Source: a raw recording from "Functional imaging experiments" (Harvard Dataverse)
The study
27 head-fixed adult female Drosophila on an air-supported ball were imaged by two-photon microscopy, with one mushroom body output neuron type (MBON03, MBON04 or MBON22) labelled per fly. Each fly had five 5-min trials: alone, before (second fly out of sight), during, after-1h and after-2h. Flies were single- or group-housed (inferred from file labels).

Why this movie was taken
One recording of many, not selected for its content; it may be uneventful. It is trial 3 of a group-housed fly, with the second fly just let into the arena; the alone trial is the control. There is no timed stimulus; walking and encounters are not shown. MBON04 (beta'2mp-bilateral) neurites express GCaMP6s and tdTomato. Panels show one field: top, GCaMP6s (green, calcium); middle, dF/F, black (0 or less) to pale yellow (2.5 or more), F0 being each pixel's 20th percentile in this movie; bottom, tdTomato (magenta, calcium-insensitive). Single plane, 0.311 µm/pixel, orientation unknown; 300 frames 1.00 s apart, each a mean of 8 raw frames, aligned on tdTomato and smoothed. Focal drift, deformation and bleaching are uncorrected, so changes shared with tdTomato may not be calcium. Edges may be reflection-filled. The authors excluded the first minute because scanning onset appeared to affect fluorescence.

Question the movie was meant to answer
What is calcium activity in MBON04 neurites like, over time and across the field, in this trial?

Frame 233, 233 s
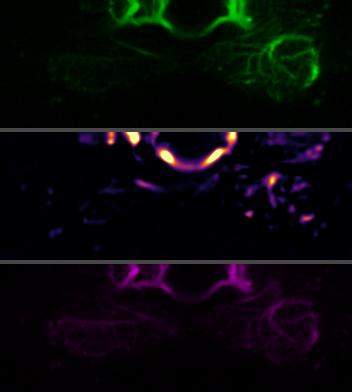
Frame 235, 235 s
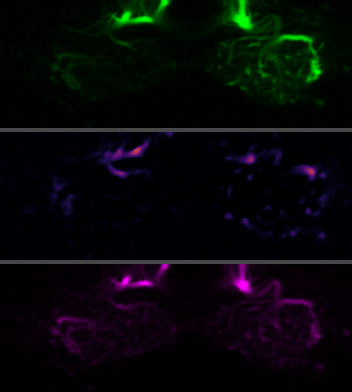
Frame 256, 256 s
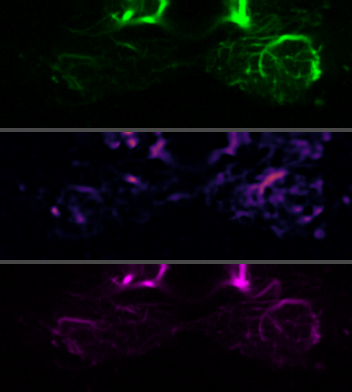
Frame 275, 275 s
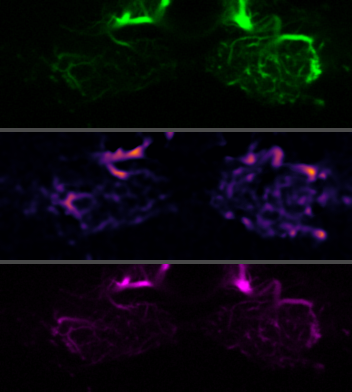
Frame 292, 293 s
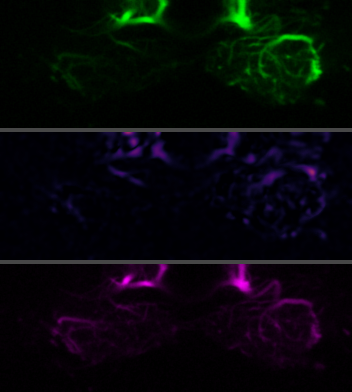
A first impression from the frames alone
Steep bilateral calcium rise after a deep trough, confined mainly to the arbors. After a decline that leaves dF/F nearly black at 248 s, low even dF/F fills fine twigs on both sides by 257 s and is still visible at 265 and 274 s. tdTomato structure changes far less. The notes measure a ratio rise of about a third in the stronger arbor and almost 90% in the opposite one between closely matched positions at 253 and 259 s, with about 5% change in the unsaturated midline processes. It is the event least explained by tissue shift and is steeper than rises in this fly's control trials. It could reflect shared Kenyon cell or dopaminergic drive, or release from inhibition at the end of the trough. No behaviour is available to explain it.

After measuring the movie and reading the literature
Real two-sided calcium jump in a memory-output neuron
In one fly, about four minutes into the trial with a second fly, calcium in both branch fields of one memory-output neuron type rose together within about six seconds; focus drift does not explain it, its cause is untested, and comparably steep rises occur in two of this fly's four other recordings, with weaker ones in the other two.

What is untested comes first: no behaviour could be aligned, no other fly was available and no input was recorded. The cause of this event, and any social meaning, is therefore open.

What is seen is one event in one fly. MBON04 carries mushroom body output from beta'2mp and sends axons to both hemispheres. Its calcium was low in both arbors around 250-254 s and then rose on both sides within about six seconds: G/R +33% in the stronger arbor, +93% in the opposite one and +3% in unsaturated midline processes. The first reader's numbers hold up.

Could the processing have made it? Each frame averages eight raw frames from a single, rigidly aligned, smoothed plane, and this brain moves in and out of focus. Averaging can hide sub-second order and blur focus within a bin; dF/F exaggerates texture because F0 is taken per pixel. About a quarter of the raw rise goes with focus. The rest does not: all 10 best-matched frame pairs rise, window-matched values are +25% and +67%, and with the event held out of the focus fit +23% and +66% remain. Of 21 matched-plane pairs above +40%, 20 span this event, against 0 of 820 pairs in the alone and before trials. The rise also reaches thicker neurites and a loop outside the right arbor, so 'fine twigs' is approximate.

Is it special? The arbors co-vary at zero lag in 5 of 5 trials, also with the midline signal removed. Focus-regressed opposite-arbor rises of at least 20% number 0, 2, 3, 4 and 8 across the trials in order; those of at least 40% number 0, 0, 1, 1 and 1. I read the event as the extreme of an ongoing bilateral fluctuation starting from a low point, at 0.65. Against this, it is three times the next largest rise in its own trial and the alone trial has nothing close.

A link to the second fly is weak. Rises of at least 40% occur in 3 of 3 trials with it and 0 of 2 without, but trial order is fixed, planes differ, counts climb steadily with time, and without this event the during trial is calmer than the before trial.

Kenyon cell drive, dopamine and release from inhibition all predict simultaneous rises and cannot be separated here. The nearest opened work is odor-evoked calcium in related output neurons (PMC4416108); what is left as new is one unstimulated bilateral rise. The record reports no such event and no open source paper was found.

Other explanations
1) Focus shift or deformation: focus components carry 24-56% of detrended arbor-ratio variance and about a quarter of this raw rise; held out and matched, +66-67% and +23-25% remain. Explains most of it: 0.04.
2) Bleaching or offset: midline +3%, robust to offset. 0.01.
3) Effect of the second fly: largest matched opposite-arbor rise is 26% alone, 24% before, 67% during, 55% at 1 h, 44% at 2 h, and rises of at least 40% occur in 3 of 3 trials with it and 0 of 2 without. Against: one fly in fixed order (the smallest possible permutation p for 3 versus 2 trials is 0.1); without frames 241-290 the during trial is calmer than before (opposite-arbor s.d. 0.070 versus 0.089; right 0.039 versus 0.053), and event counts climb with trial order, which time alone would give. 0.1.
4) Release from inhibition: the deep trough fits, but so does a fluctuation returning to its mean. Untestable here. 0.15.
5) Walking or arousal: compatible with the main explanation. Untested: the behaviour movie could not be opened and is not frame-matched.

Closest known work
Nearest opened: PMC4416108 (opened at passages), odor-evoked calcium in the related M4/M6 output neurons. Same: neighbouring glutamatergic cell types, calcium imaging. Differs: evoked by odor, different type. Left as new: only an unstimulated, focus-controlled, bilateral rise in MBON04 of one fly.
PMC4273437 (opened at passages): anatomy of MBON-beta'2mp-bilateral, sparse beta'2mp dendrites and dense bilateral axons; no activity.
PMC4273436 (opened at passages): lists MBON-04 and behavioural roles of its driver group; no ongoing activity in the passages read.
PMC8354444 (opened at passages): a model paper citing locomotion and novelty signals in mushroom body dopamine neurons, a candidate drive.
PMC7582864 (opened at passages): social encounters and gamma Kenyon cells by CaLexA; other cells, no second-scale dynamics.
PMC12889419 (abstract only): larval interhemispheric odor integration.

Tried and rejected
Focus as main cause: rejected by matched pairs, offset tests, and regression with the event held out. Left-right order: none at 1 s. Uniqueness to this trial: rejected (2 of 4 other trials comparable). Larger percentage rise in the opposite arbor as special: rejected, it fluctuates 1.7-2.2 times more than the right in 5 of 5 trials. 
Results that went against my reading: the alone trial has no focus-regressed rise of 20%, so 'in every recording, including alone' in my first version was too strong; the event is 3 times the next largest in its trial; midline and arbor signals still correlate after focus regression (0.67-0.73 in before and 1 h, about 0.3-0.5 elsewhere), so part of the shared fluctuation is not arbor-specific, though arbor-arbor correlation survives removing it; block-held-out focus regression leaves larger residuals (opposite-arbor s.d. 0.085-0.194 against 0.063-0.117 in-sample), so focus regression generalises poorly and matched frames are the better test. Behaviour movie unavailable; one search refused.

